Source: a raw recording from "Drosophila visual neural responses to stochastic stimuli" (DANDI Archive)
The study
The authors changed ion channel expression in single cell types of the fly's motion-detection circuit, and imaged T4 (light edges) and T5 (dark edges) direction-selective neurons to ask how the timing of their inputs relates to speed tuning.

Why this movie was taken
It is one of many recordings in the collection. By its label it is a genetic control: slo overexpression transgene with no target cell type. A living female Drosophila's optic lobe was imaged by two-photon microscopy (930 nm). T4 and T5 express GCaMP6f, which brightens as calcium rises. Left: fluorescence, fixed contrast. Right: dF/F against each pixel's 25th percentile in this clip, -37.4% (black) to +399.7% (white), dim pixels damped. The clip covers 0 to 59.69 s of a longer recording: 195 frames, each averaging 4 raw frames, about 0.31 s apart, assuming 13 Hz (the series header says 3 Hz, taken as an error). Scale not recorded. The session included sine-wave gratings, but what was shown during this clip is not stored. Stripes or uniform flicker are probably stray stimulus light. Stored frames appear motion-corrected, and 18 raw frames were moved back, so black margins and jumps may be artefacts. Bleaching is uncorrected; the picture may be rotated or mirrored.

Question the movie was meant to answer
Does calcium in T4 and T5 neurons change during this minute of the session, and if so, where and when?

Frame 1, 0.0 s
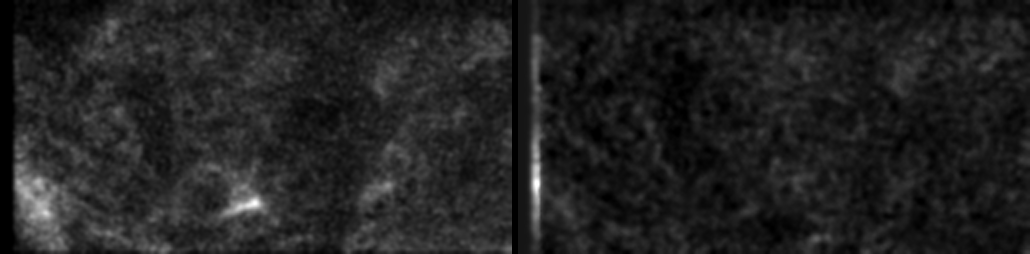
T4 and T5 neurons compute visual motion in the fly's optic lobe. From other work, T4 dendrites in the medulla compare light-edge inputs from neighbouring points in space, and T5 dendrites in the lobula do the same for dark edges. Inputs arriving with different delays make each cell prefer one direction, and four subtypes send axons to four lobula plate layers, one per direction. Depolarization opens calcium channels, and GCaMP6f reports the calcium rise over a few hundred milliseconds.

The wider study alters channels such as Slo, a calcium-activated potassium channel that helps repolarize neurons, to shift input timing. Here the slo transgene has no driver, so channel expression should be near normal, and this fly probably shows ordinary T4/T5 activity.

At the start the population looks quiet. Resting GCaMP6f is faint across most of the neuropil, with a short, intense process and a brighter patch at one margin, which could reflect dense neurites, high expression or sustained calcium. Neither stands out in dF/F, and the enlarged neuropil shows only weak mottling, so no layer or cell group is clearly active. The one strong dF/F strip follows the image border and is best read as a motion-correction artefact, not calcium.

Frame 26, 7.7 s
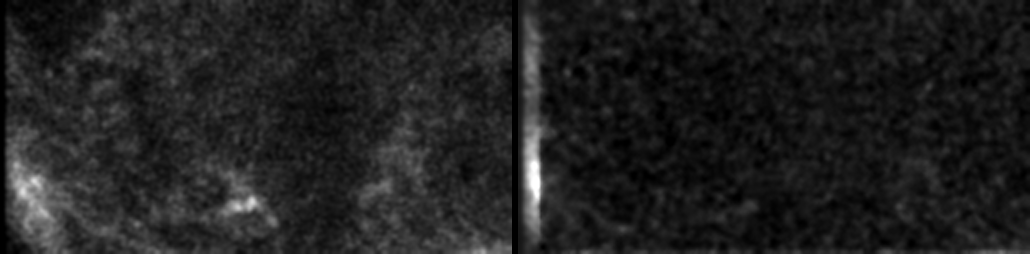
The T4 and T5 population stays quiet through these eight seconds. A calcium response to a moving grating should lift GCaMP6f in a connected layer or patch of neuropil, but dF/F shows only weak mottling with no group rising and falling. This would fit a still or blank scene, since these cells need edges moving in their preferred direction to depolarize strongly. Motion that they do not prefer, or that misses their receptive fields, could look the same.

Part of the mottling keeps the same layout for seconds, which flickering noise or brief calcium signals would not do. It probably marks neurites lying in a slightly different focal plane from the one that sets most of the clip's baseline.

The intense process and the margin patch stay bright without a sustained dF/F rise, which favours dense or strongly expressing neurites over new calcium entry. The process changes from a single bar to a branched, then beaded outline, and neighbouring arbors change shape too, probably because slight brain movement brings different neurites into focus. The border strip widens as the black margin shrinks, supporting the earlier artefact reading.

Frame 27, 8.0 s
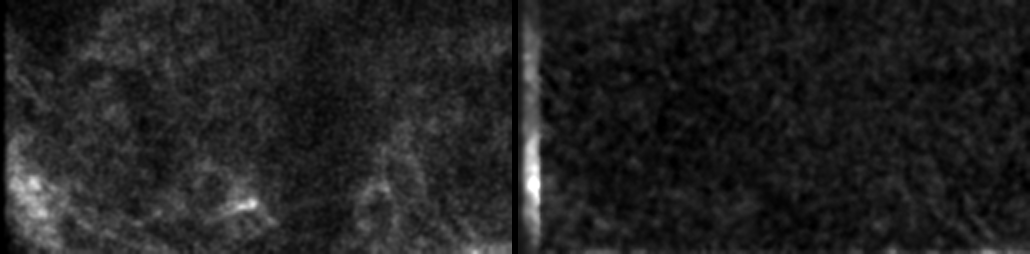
The T4 and T5 neurons show no calcium response over this third of a second. The enlarged neuropil's faint mottling partly rearranges between the two frames without getting clearly brighter overall. GCaMP6f generally takes several hundred milliseconds to dim after calcium falls, so a real transient in a terminal or dendrite should still glow in the same place one frame later. The part that does stay in place already had much the same layout several seconds earlier, so it is probably a steady difference in focus from the baseline, while the changing part is photon noise.

The neurites themselves look different. The beaded process is again a slim bar, and thin, looping outlines appear in the arbors on either side of it. Fine diagonal fibres show near the far lower margin, where dF/F picks up only weak matching streaks. Calcium entry would brighten existing arbors rather than redraw their shapes, so the brain has probably shifted slightly and brought other neurites into focus. This supports the earlier reading of brain movement, though a very small local signal could be hidden by it.

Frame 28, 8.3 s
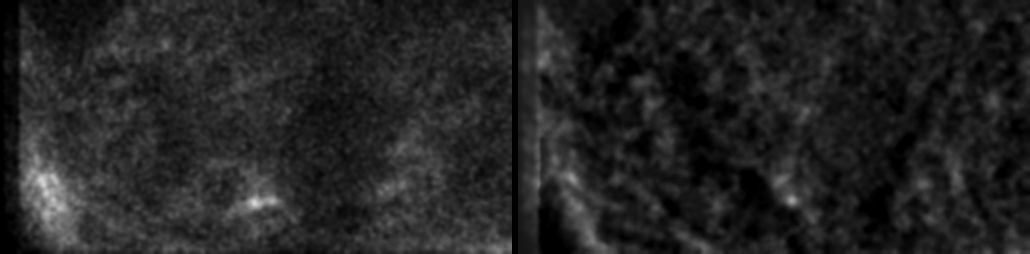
Most T4 and T5 neurons still give no clear sign of calcium entry, although dF/F becomes patchier across the neuropil. The margin neurites and the intense process move together in the same direction within a third of a second. In dF/F, the margin patch leaves a dark zone where it had been and a brighter rim where it now lies, and a small spot beside the process fits the same displacement. Calcium entry would brighten neurites where they are, without a matching dark zone behind them.

One group may be an exception. When the displaced tissue is followed, a patch in the central neuropil is already about 40% brighter than just before the jump, while the neuropil beside it changes by only a few percent. That could be the start of a local calcium rise, or neurites entering focus.

The black border widens in the same direction, so at least part of this jump probably comes from motion correction. The looping outlines and fine fibres also blur or disappear, suggesting that the brain itself moved, perhaps with a small shift in focus. The patch should count as activity only if it persists once the neurites settle.

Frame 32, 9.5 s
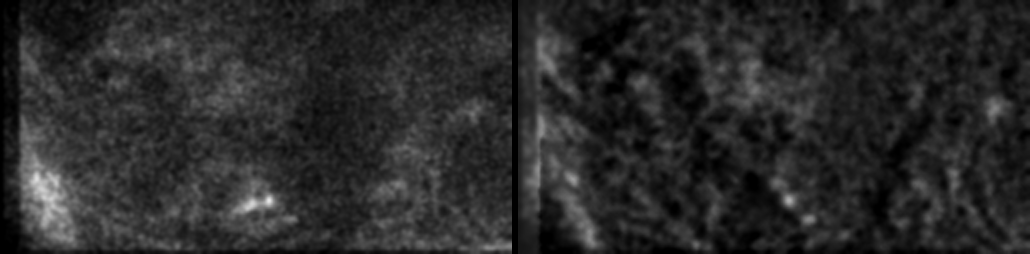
Most T4 and T5 neurons probably remain near rest, with the brain or its registered image held in a displaced position for somewhat over a second. Much of the dF/F pattern now persists from frame to frame, so it is not just photon noise, but it comes in bright and dark pairs. The margin patch keeps its bright rim and dark zone, the neuropil edge brightens where it meets the dim gap, and a dark stripe lies where the gap now overlaps the arbors beyond. Calcium entry would not readily produce these matched losses. The pattern weakens at 9.5 s as the border partly refills, suggesting some of the shift is reversing. Persistence alone therefore does not show activity while the neurites stay displaced.

A diffuse patch in the central neuropil behaves differently. Followed with the moving tissue, it climbs steadily to about twice its resting brightness by 9.5 s, while neuropil elsewhere changes by about a tenth or less. A group of T4 or T5 neurites is therefore probably taking up calcium there, although a local focus change is not excluded. A small spot in the far arbor also begins to brighten in the last two frames.

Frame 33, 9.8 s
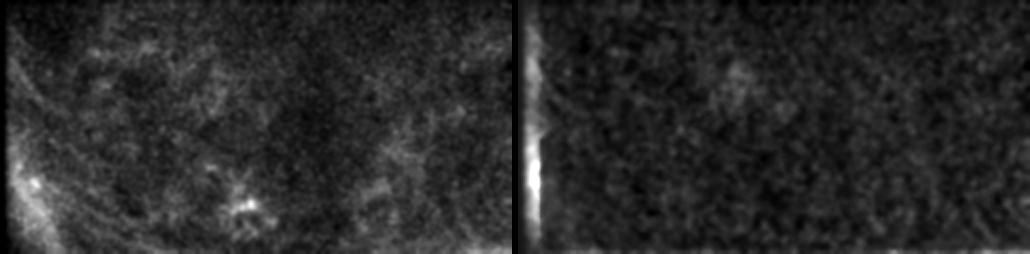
The T4 and T5 neurons settle back into their earlier position, and most of the apparent activity vanishes with the displacement. The margin patch loses its paired bright rim and dark zone, and the dark stripe along the gap disappears, all within a third of a second. The thin looping outlines and diagonal margin fibres sharpen again, so the brain has probably also returned toward its earlier focus. The intense border strip is the margin patch filling pixels that are often blank.

One candidate clearly survives: the diffuse patch in the central neuropil shifts with the tissue and stays about twice as bright as before the jump. A shift artefact should have cancelled here, and the surrounding neuropil is almost unchanged, so a local group of T4 or T5 neurites probably holds raised calcium, although a remaining focus change could contribute. Whether it fades in place over the next second will help decide. The spot in the far arbor is hard to see in dF/F, but its neurites remain roughly a third above rest once the displacement is taken out, so it is not settled as an artefact.

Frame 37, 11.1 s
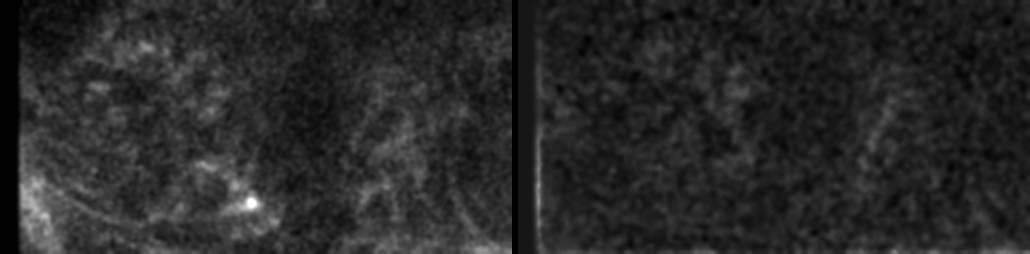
A small group of T4 or T5 neurites in the far arbor probably has a brief calcium rise, joining the central patch as a real candidate. The compact spot there, already faintly raised, jumps to more than twice its resting fluorescence at 10.2 s, weakens at 10.5 s and is almost gone by 10.8 s. The fast rise and slower fall suit GCaMP6f, and no matching dark zone appears beside it. A brief local depolarization, perhaps from an edge crossing a few receptive fields or from spontaneous input, could produce this, but the stimulus is unknown.

The diffuse patch in the central neuropil holds until 10.5 s, then breaks up and weakens in place, as a small calcium signal should. Focus is still drifting, however: the intense process condenses into a round bead about a third brighter than it was before 8 s, and a long margin fibre sharpens by 11.1 s. A faint new streak along the edge of the far arbor could come from the same drift and stays provisional. Most of the population remains quiet.

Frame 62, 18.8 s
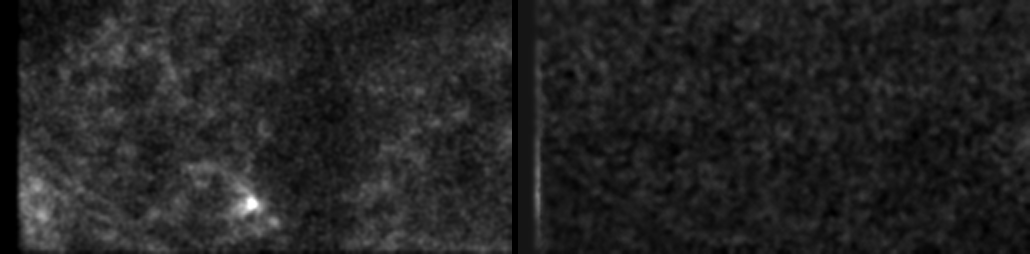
T4 or T5 neurites carry a weak calcium signal from the near neuropil across the gap into the far arbor, then return to rest. At 12.3 s dF/F is raised diffusely across the central neuropil, mostly on the side facing the gap. At 12.6 s the rise sits beside the intense process, at 12.9 s in the base of the gap, and at 13.2 s at the near edge of the far arbor. By 13.5 to 13.8 s two oblique bands brighten farther out in the arbor, and by 14.2 s they have faded. Each site rises roughly onefold for about half a second.

Such an ordered path suggests successive local depolarization, as when an edge crosses neighbouring receptive fields in a retinotopic map, although the stimulus is unknown.

Neurites hardly move while the signal travels, so displacement cannot explain the order. The thin margin fibre shows in dF/F too, so some slow focus change contributes. The intense process brightens slightly more as the signal passes. From 14.8 s only traces remain, both regions are quiet from 16.3 s, and by 18.8 s the far arbor is fainter and less defined, through lower calcium, focus drift or both.

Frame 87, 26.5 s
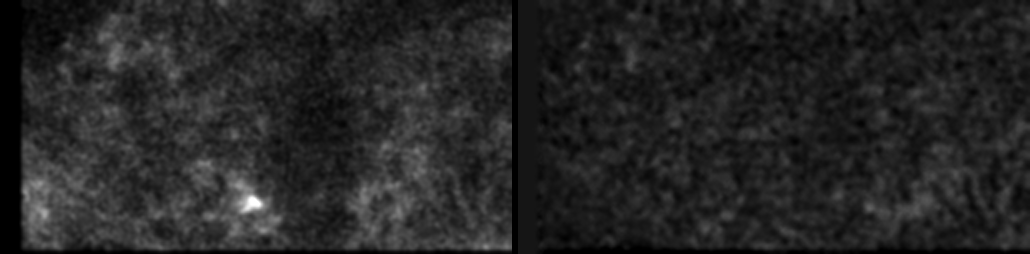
T4 and T5 neurites stay near rest until about 24 s, then a second weak calcium signal crosses from the near neuropil to the far arbor. At 24.6 s a strand brightens in the near neuropil beside the gap. At 24.9 s the rise has reached the base of the gap next to the intense process, and at 25.2 s it lies within the gap along a faint strand joining the two regions. At 25.8 s an oblique band lights the lower far arbor at about twice its resting fluorescence, and it fades from 26.2 s on. A spot higher in the far arbor begins early, at 24.9 s, so the order is not perfect there.

This crossing follows the one at 12.3 s by 12.3 s and runs the same way. T4 or T5 neurites in successive columns are therefore probably depolarized by a repeated moving stimulus, although two events are few.

Movement is a weaker explanation. A thin blank margin appears along the lower edge, but the neurites shift hardly at all and the resting outlines keep their form. A tiny spot at the outer edge of the near neuropil from about 24.0 s is too small to interpret.

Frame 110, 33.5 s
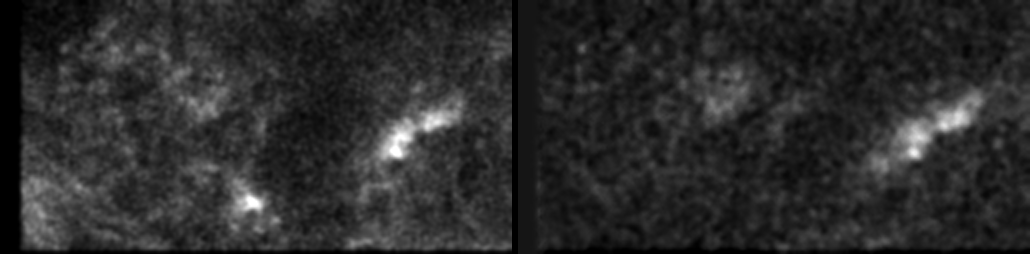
T4 or T5 neurites in the far arbor undergo the strongest calcium rise so far. After the weak signal in the lower far arbor fades by 28.9 s, that region stays quiet through 32.3 s. At 33.2 s only the outer end lights up, and by 33.5 s a segmented, oblique band has brightened several-fold in dF/F and strongly in fluorescence. The intense process and margin neurites hold their positions and the band has no matching dark zone, so displacement is a poor explanation.

The outer end leads, so neighbouring neurites probably depolarize in quick succession, opening calcium channels. The brighter clumps could be adjacent columns or clusters of terminals. The band lies away from the lower band that lit at 25.8 s, so it probably marks a different synaptic layer or direction subtype, but neither layer nor stimulus is identified.

A rounded patch in the central neuropil is weakly raised from about 29 s and steps up to about twice its resting level at 32.9 s, just before the band appears. Focus drift may explain its slow start, while the later step suggests shared visual drive. My earlier candidates are weaker than this response.

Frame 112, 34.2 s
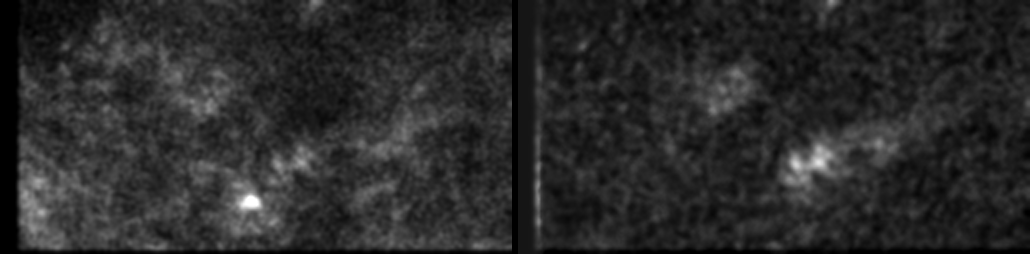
Calcium activity sweeps along the far-arbor band and into the gap, so neighbouring T4 or T5 neurites depolarize in sequence. The far end peaks first, the base of the arbor at 33.8 s, and by 34.2 s the brightest clumps lie inside the gap, beside the intense process, while the far end has nearly faded. The gap responds as strongly as the arbor, at about three times its resting fluorescence, so T4 or T5 neurites run through it despite its low resting signal. The intense process stays in place, so displacement cannot explain the sweep; its rounder outline allows only a small focus change.

T4 and T5 arbors are retinotopic, with neighbouring columns viewing neighbouring points. An edge crossing the visual field would therefore probably produce this travelling signal, each group calming once the edge passes. It runs opposite to the weaker crossings at 12 to 14 s and 25 s and uses other sites in the far arbor, as expected if the reversed motion drives another direction subtype.

Each site falls to about half in one frame and a fifth in two, a fall GCaMP6f can follow. The central patch stays raised without sweeping, and a new spot at the upper margin needs further frames to judge.

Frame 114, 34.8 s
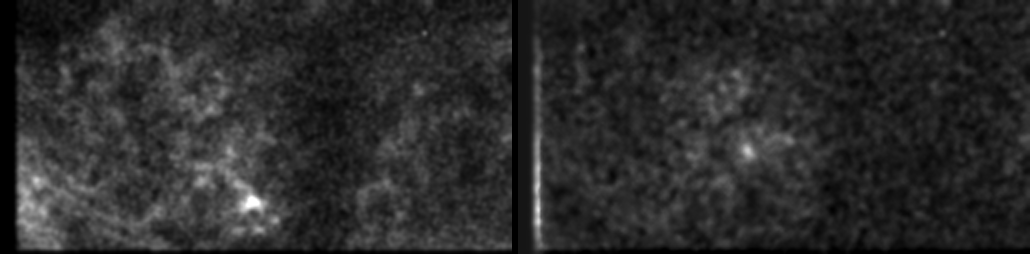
The calcium signal leaves the gap and carries on into the near neuropil, weakening as it goes. By 34.5 s the band has lost its long tail and its bright clumps have broken into a dimmer, wider patch around the intense process. By 34.8 s a compact spot and a faint arc remain, farther into the near side. Successive groups of T4 or T5 neurites probably depolarize and recover as an edge moves on. Because the gap itself lit up on the way, the path is continuous, as one retinotopic map would require.

The thin outlines and diagonal margin fibres sharpen somewhat over the same interval, so focus is changing a little. An active layer lying obliquely to the focal plane could seem to travel as the brain shifts in depth. However, resting structures away from the signal keep their form while each site lights for only about half a second, and the earlier crossings ran the other way, so real travel is the likelier reading.

The central patch is still raised, while the spot at the upper margin has gone, too brief to interpret.

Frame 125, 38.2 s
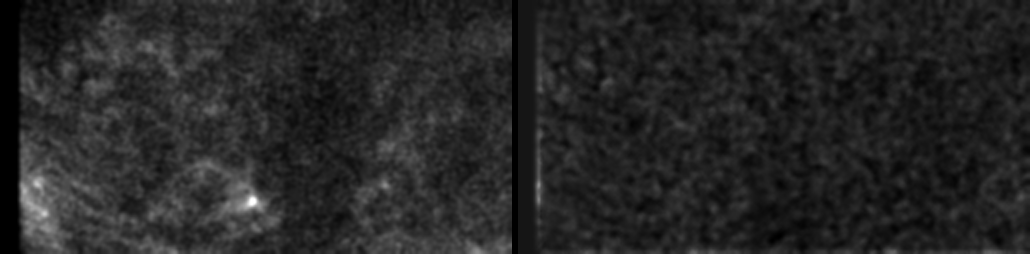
The T4 and T5 neurites return to rest after the sweep spreads into the central neuropil. The compact spot on the near side dims, and at 35.1 s the signal reaches the central patch and a diffuse area below it, the patch standing at about twice its resting level. By 35.7 s a weak rise of about 40% lies toward the upper margin of the near neuropil, so the travelling activity probably continues there before it ends. The patch has halved by then, is more diffuse and weaker through 36.3 s, with only traces at 36.9 s and a flat dF/F by 38.2 s.

The intense process and the looping outline beside it stay in nearly the same place during this slow decline, so falling calcium is the likelier cause of the patch's loss, which strengthens its case as a real response. Pumps and exchangers probably clear the calcium once input stops. A decline over about two seconds is slower than GCaMP6f alone usually gives, so weak input or staggered activity among many neurites may have continued. Slight focus drift is still possible, as the process looks more compact at 38.2 s.

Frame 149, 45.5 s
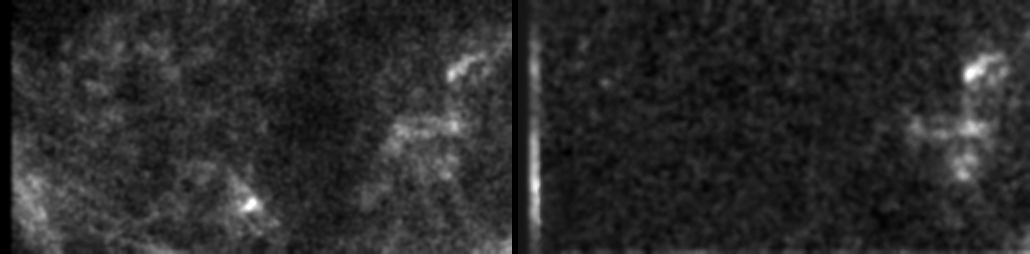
Neurites of T4 or T5 in the far arbor have a second strong calcium rise, after staying near rest until at least 45.2 s. Only a spot at the outer edge of the arbor interrupts the quiet, at 43.1 s, and it is too brief to interpret. By 45.5 s, separate clumps shine well above baseline in dF/F, the outermost at more than three times rest, and clearly in fluorescence, joined by a faint strand and a crossbar. The registered image had already shifted by 43.1 s without lighting these sites, and the intense process neither moves nor changes outline as they appear, so calcium entry is the likelier cause.

The branched outline differs from the continuous band at 33.5 s. It probably reflects a few neurons, or terminals in several columns or layers, depolarizing within a third of a second. The central neuropil stays flat, so the shared visual drive I suggested at 33.5 s is not a consistent rule.

The onset comes 12.3 s after the far arbor first lit at 33.2 s, the same interval as between the two crossings at 12.3 and 24.6 s. That favours a repeated visual stimulus over spontaneous input, although what was shown is unknown.

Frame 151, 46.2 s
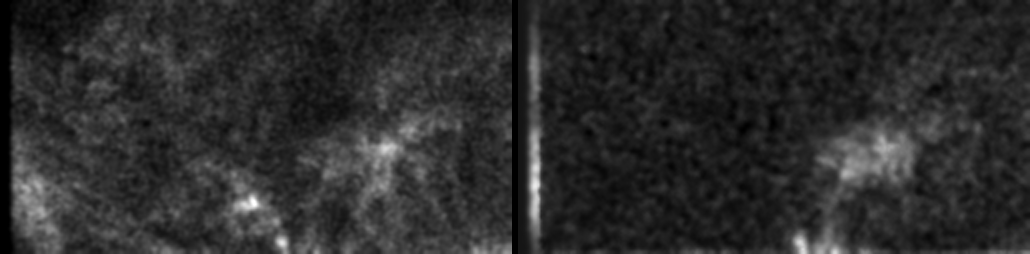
The far arbor's second calcium rise turns into another sweep toward the gap, in the same direction as at 34 s. The outermost clump leads at 45.5 s and dims by 45.8 s, when a curved band nearer the gap is brightest. By 46.2 s the band has faded into a broad patch reaching into the gap, with a thin strand running to new spots at its base. T4 or T5 neurites therefore probably depolarize and recover in sequence, so the branched outline at 45.5 s was more likely the start of a sweep than a few isolated neurons.

The repeated direction suits an edge crossing a retinotopic map. With the weaker crossings at 12 and 25 s, there are now two passes each way, 12.3 s apart within each pair, which suggests a repeated stimulus that reversed direction. The intense process stays in place, though it splits into lobes and a bead sharpens beside it, either from a small focus change or from active neurites next to it. The basal spots touch the image edge, so they are less secure. The central neuropil stays flat.

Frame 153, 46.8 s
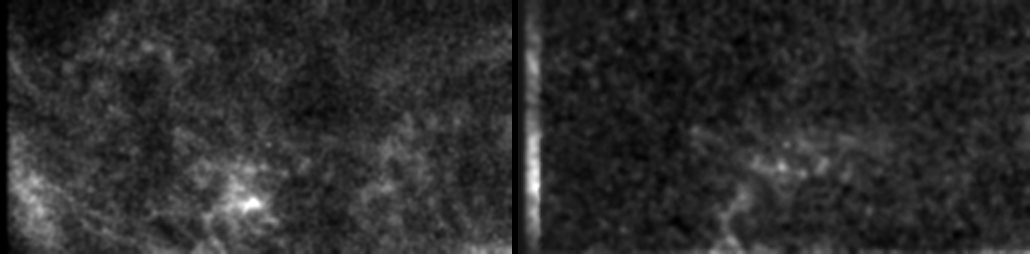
The second calcium sweep crosses the gap and reaches the near neuropil, as the first did at 34.8 s, so T4 or T5 neurites along this path probably depolarize and recover in turn again. By 46.5 s the broad patch in the far arbor has narrowed to a few clumps on its gap side, and the gap itself is at its peak. By 46.8 s these have dimmed, and weaker clumps surround the intense process, with a thin strand running down its near side. Fluorescence also rises as a haze around the process, while the process holds its position, so lateral displacement does not explain the movement.

The repeated route makes chance activity less likely and would suit an edge crossing the visual field again. A focal plane sliding through an oblique layer could imitate travel, and the strand does seem to reappear nearer. But the diagonal margin fibres stay much as they were through this sweep, and resting outlines elsewhere keep their form, so focus change probably plays only a small part. The process itself looks altered mainly because active neurites now overlie it.

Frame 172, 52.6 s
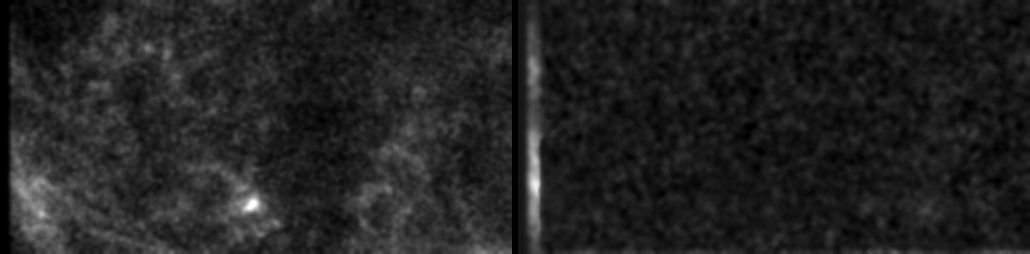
The second sweep continues deep into the near neuropil before it ends. At 47.1 s a compact group of T4 or T5 neurites just beyond the intense process brightens to more than twice its resting fluorescence. At 47.4 s the signal splits into a broad patch higher in the neuropil and a smaller cluster on the side away from the gap. By 47.7 s the patch lies at the upper margin, with a small spot below it, and both are dimming. From the outer far arbor to this margin, neighbouring groups have therefore depolarized and recovered in turn over about two seconds, as an edge crossing the visual field would produce.

The patch is only a trace by 48.6 s and gone by about 49.8 s, a decay GCaMP6f could produce with a little weak continuing input. The site of the earlier central patch takes almost no part.

The lower far arbor then shows only faint oblique streaks at 49.8 and 50.8 s, too weak to call a response, and dF/F is flat by 52.6 s. The looping outlines beside the process, masked or blurred at 46.8 s, are clear again at 47.7 s, so active neurites had probably covered them, although a brief focus change is possible.

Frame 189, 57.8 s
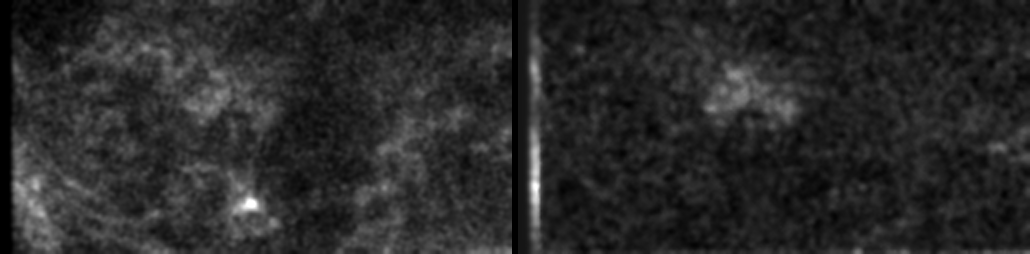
T4 or T5 neurites in the upper near neuropil, on the side facing the gap, have a strong calcium rise after about four seconds of rest. dF/F is flat through 56.0 s, shows a trace there at 56.6 to 56.9 s and climbs through 57.2 s. By 57.8 s, several joined clumps with a lobe toward the gap stand at about twice their resting fluorescence. The intense process and its looping outline hold their positions, and no matching dark zone appears, so calcium entry is the likelier cause, though slight blurring in the far arbor allows a small focus change. The clumps are probably terminals or dendrites of several neighbouring columns driven together.

The site is the one that held the central patch near 9 to 11 s and 30 to 36 s, so the same neurites are probably being driven again. The rise follows the second sweep by about 12 s, as the sweeps followed each other, which strengthens the case for a repeated stimulus. It does not start in the far arbor, perhaps because another direction or edge polarity recruits different neurites. Faint spots at the far arbor's outer edge could be the start of another response, but need later frames.

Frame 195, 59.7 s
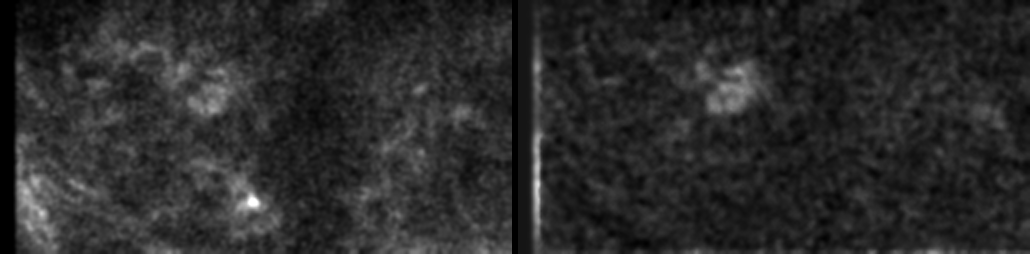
Neurites of T4 or T5 in the upper near neuropil keep their calcium raised for about two seconds, and the clip ends before they recover. The main clumps climb to about three times rest at 58.8 s and are still well raised, though falling, at 59.7 s, while the lobe facing the gap fades by about 59.4 s. That outlasts a single brief GCaMP6f transient, so input probably continues to a small group of columns. The clumps hold their site while the margin fibres and looping outlines sharpen and soften again, so focus drift alone is a poor explanation.

No sweep develops: the faint spots at the far arbor's outer edge give way to a stationary spot that about doubles in brightness near 59 s, beside thin streaks that match fibres coming into focus. The spot lies where a brief rise occurred at 10.2 s, and then, too, the central patch was active. The same two groups have probably responded together again after about 49 s, four times the 12.3 s interval, which supports a repeating stimulus sequence.

Over the minute, calcium changes in brief, local episodes: near 9 to 10 s, two weak crossings toward the far arbor near 13 and 25 s, two strong sweeps back near 34 and 46 s, and the clumps near 58 s. Most of the population is near rest in between.

